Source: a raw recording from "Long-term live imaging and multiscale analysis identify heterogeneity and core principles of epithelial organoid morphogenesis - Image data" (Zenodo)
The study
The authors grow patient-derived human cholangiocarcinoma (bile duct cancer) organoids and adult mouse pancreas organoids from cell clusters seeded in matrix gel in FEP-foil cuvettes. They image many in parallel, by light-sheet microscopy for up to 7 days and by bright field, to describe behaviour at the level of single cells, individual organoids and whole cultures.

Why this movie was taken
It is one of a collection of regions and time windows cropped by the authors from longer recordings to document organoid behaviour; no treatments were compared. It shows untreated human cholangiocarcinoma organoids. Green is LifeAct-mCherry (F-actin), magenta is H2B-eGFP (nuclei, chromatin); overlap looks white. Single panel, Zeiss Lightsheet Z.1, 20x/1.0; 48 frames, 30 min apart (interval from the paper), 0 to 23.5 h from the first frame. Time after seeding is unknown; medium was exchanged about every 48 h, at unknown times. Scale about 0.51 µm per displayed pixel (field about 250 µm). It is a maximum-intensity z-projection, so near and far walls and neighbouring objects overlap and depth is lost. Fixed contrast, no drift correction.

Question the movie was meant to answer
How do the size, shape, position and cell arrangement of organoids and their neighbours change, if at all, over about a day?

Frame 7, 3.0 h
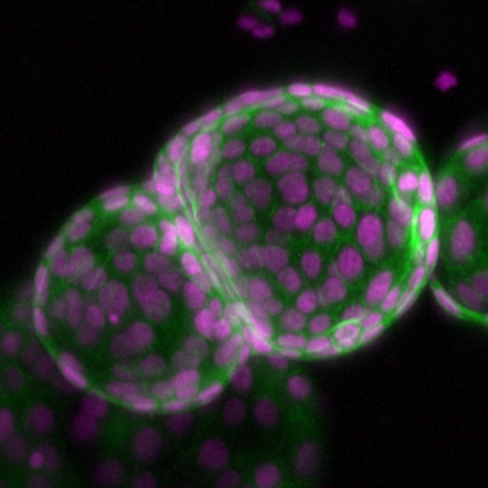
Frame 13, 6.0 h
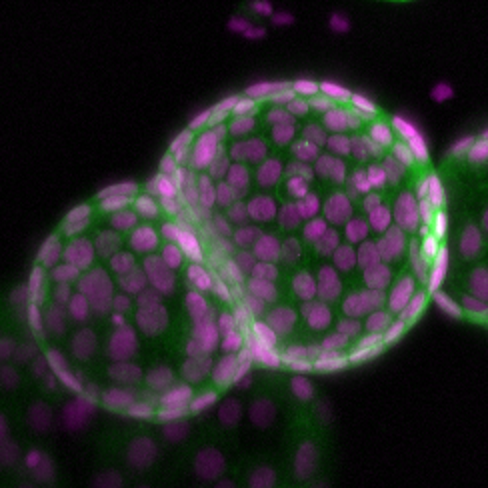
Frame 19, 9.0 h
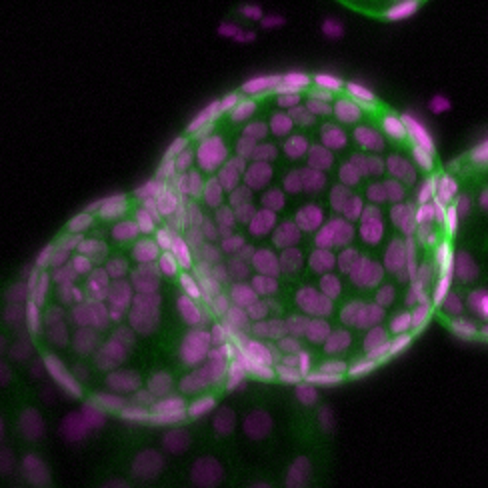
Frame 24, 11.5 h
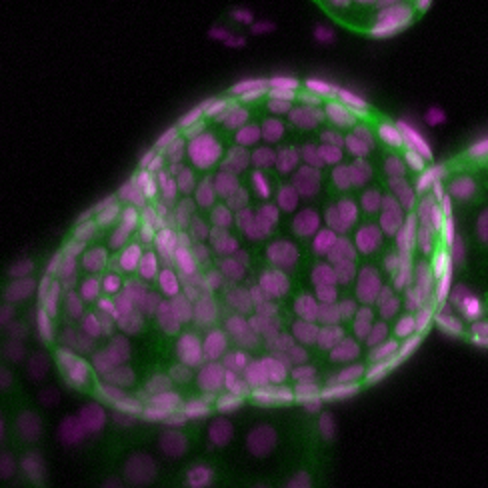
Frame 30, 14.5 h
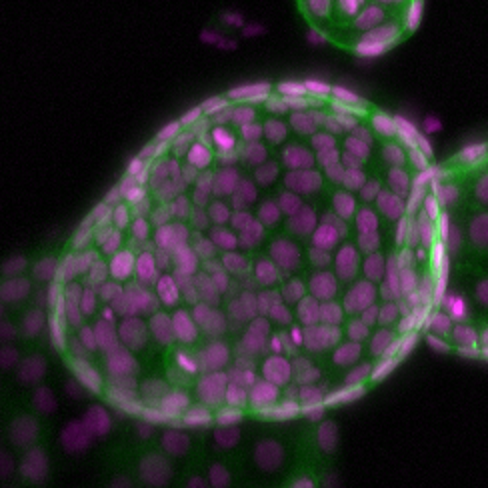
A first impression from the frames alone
Smaller cyst drains in one half-hour step before the septum visibly opens. Frames: between 8.5 and 9.0 h the septum shifts 10-14 µm toward the smaller cyst. The smaller cyst shrinks and its face-on nuclei crowd, while the central cyst gains; the lower septum visibly frays only from 10.0 h. Known: at similar wall tension the smaller of two pressurised shells has the higher pressure, so opening a channel should drain it into the larger. Inference: fusion has two stages, a pinhole that equalises pressure within 30 min, then slower tissue remodelling over about 5 h. The abrupt onset suggests a threshold, such as one junction failing, more than gradual thinning.

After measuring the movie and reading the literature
Smaller cyst drains before dividing wall breaks down
In the one merging pair filmed, two touching fluid-filled bile-duct-cancer organoids abruptly changed size, the smaller shrinking by about a fifth of its estimated volume in half an hour while the larger swelled, about an hour before most of the wall between them visibly broke down.

What could not be tested comes first: there are no z-stacks, no dye and no second fusing pair. This is one event (1 of 1), seen in a cropped maximum projection every 30 min.

Two touching cholangiocarcinoma cysts grow side by side for 8.5 h, separated by a double line of actin. Between frames 18 and 19 (8.5 to 9.0 h) that line moves 9-12 µm toward the smaller cyst at 4 of 4 positions; in 17 of 17 earlier steps it moved about 1 µm or less. The smaller cyst turns from growth to shrinkage and the central cyst expands faster. Optical flow, which does not use the fits, gives -14.7% and +10.8% areal strain, outside all 8 earlier steps measured. Debris, brightness and a dividing cell's stage argue against a stage jump, splice or long gap.

As spheres cut by the septum, and with earlier growth subtracted, the smaller cyst loses about 186 and the central gains about 210 thousand µm³ in the first step. The sizes agree, but this is not a strict balance: the two model spheres meet poorly at frame 18, and moving the septum builds in part of the match. The central cyst's outward expansion still favours transfer between lumens over a leak into the gel. Drainage is not over in one step: about 60% of the three-step loss falls in the first, and the smaller cyst's surface keeps contracting to frame 24.

The wall still looks continuous at 9.0 and 9.5 h and clearly loses contrast from 10.0 h. Against a clean order, its lowest position is already slightly dim at 9.0 h, and projection could hide a hole facing the viewer. So 'before most of the wall breaks down' is supported; 'before any opening' is not. The wall bowed slightly toward the central cyst before and was flat after, as higher pressure in the smaller cyst would give, but by only 1-3 pixels. A pinhole and a junction threshold remain inferred.

None of 3 other movies shows a clear fusion; a touching, unfused pair in hCCAO_05 shows no such reversal up to frame 92.

The source describes an opening that joins the lumens and then expands, without volumes in the passages read; its Fig. 2 or Video 3 may show this pair. The nearest opened paper, PMC12238380, reports pressure-driven fusion with one lumen growing as its neighbours shrink beforehand, within single cysts; small-to-large flow is standard theory (PMC8445475). What is left as new is one timed case between two separate organoids.

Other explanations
1. A larger tear already present at 9.0 h, hidden by the maximum projection or starting at the lower edge (about 40% as the form of opening). For: a projection cannot show a hole facing along z; the lowest septum position dims at frame 19. Against: the double line is continuous through frames 19-20, and contrast at 4 of 5 positions is not reduced at frame 19. Transfer between lumens would be the same; only 'pinhole first' would fail.
2. The smaller cyst leaked outward into the gel (about 8%). For: collapses into the medium are described in the paper, and hCCAO_03 shows a slow decline. Against: the central cyst's outer wall and surface expanded abruptly in the same step (+10.8% area).
3. Active contraction of the smaller cyst or septum without flow between lumens (about 5%). Against: does not explain the central cyst's outward expansion.
4. Rotation or depth shift changing the projection (about 5%). For: depth is lost, and upper septum contrast rises at frame 19 (82 to 110), as a change in tilt could cause. Against: smooth strain of opposite sign in both cysts.
5. Frame gap, splice or stage jump (<2%). Against: debris continuity and mitotic stage.

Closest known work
PMC12238380 (Lu et al. 2025; passages opened) is nearest. In MDCK cysts and pancreatic spheres, neighbouring lumens fuse by breaking the separating junctions, driven by hydrostatic pressure; the lumen index of one lumen rises while its neighbours' falls before fusion; fluid injection induces fusion within minutes. Differs: several lumens inside one small cyst, not two separate large cysts with a double wall. Left as new: one timed case between two separate organoids, with the size change put about an hour before broad wall loss.
PMC7903752 (source; passages opened): same organoids, opening then cell migration into one monolayer; no fluid transfer measured in the passages read.
PMC8445475 (coarsening theory; passages opened): flow from small to large lumens by Laplace pressure, reversible by osmotic asymmetry. Same direction; microlumen theory.
PMC13571819 (lumen review; passages opened): cites a 2026 MDCK study of growth and fusion between cysts (André et al.), which a search did not find and which was not read; it could already contain this.
PMC6514079 (chick intestinal organoids; passages opened): frequent organoid fusion, prevented by ROCK inhibition; no lumen volumes in passages read.
PMC8097322 (airway organoid fusion; abstract opening only): organoids fuse to a continuous lumen.

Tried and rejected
Time gap or stage jump: rejected from debris continuity and mitotic stage. Leak only to the outside: disfavoured by the central cyst's expansion. The first volume run used raw septum peak positions, which hop between the two lines of the septum; cumulative cross-correlation shifts replaced them, giving similar results (-198 / +273; a check: -174 / +242). Jumps in hCCAO_05 (frames 26-28) and early hCCAO_03 were not fusions: the first looks like a field shift, the second early cyst inflation. The hCCAO_05 fit fails after frame 92. Main-movie fits after about frame 22 are not used for volume, as the shapes stop being spheres; the smaller-cyst fit is unstable in frames 6-14. A precise volume balance is not claimed, because of the rim mismatch and the built-in part of the match.

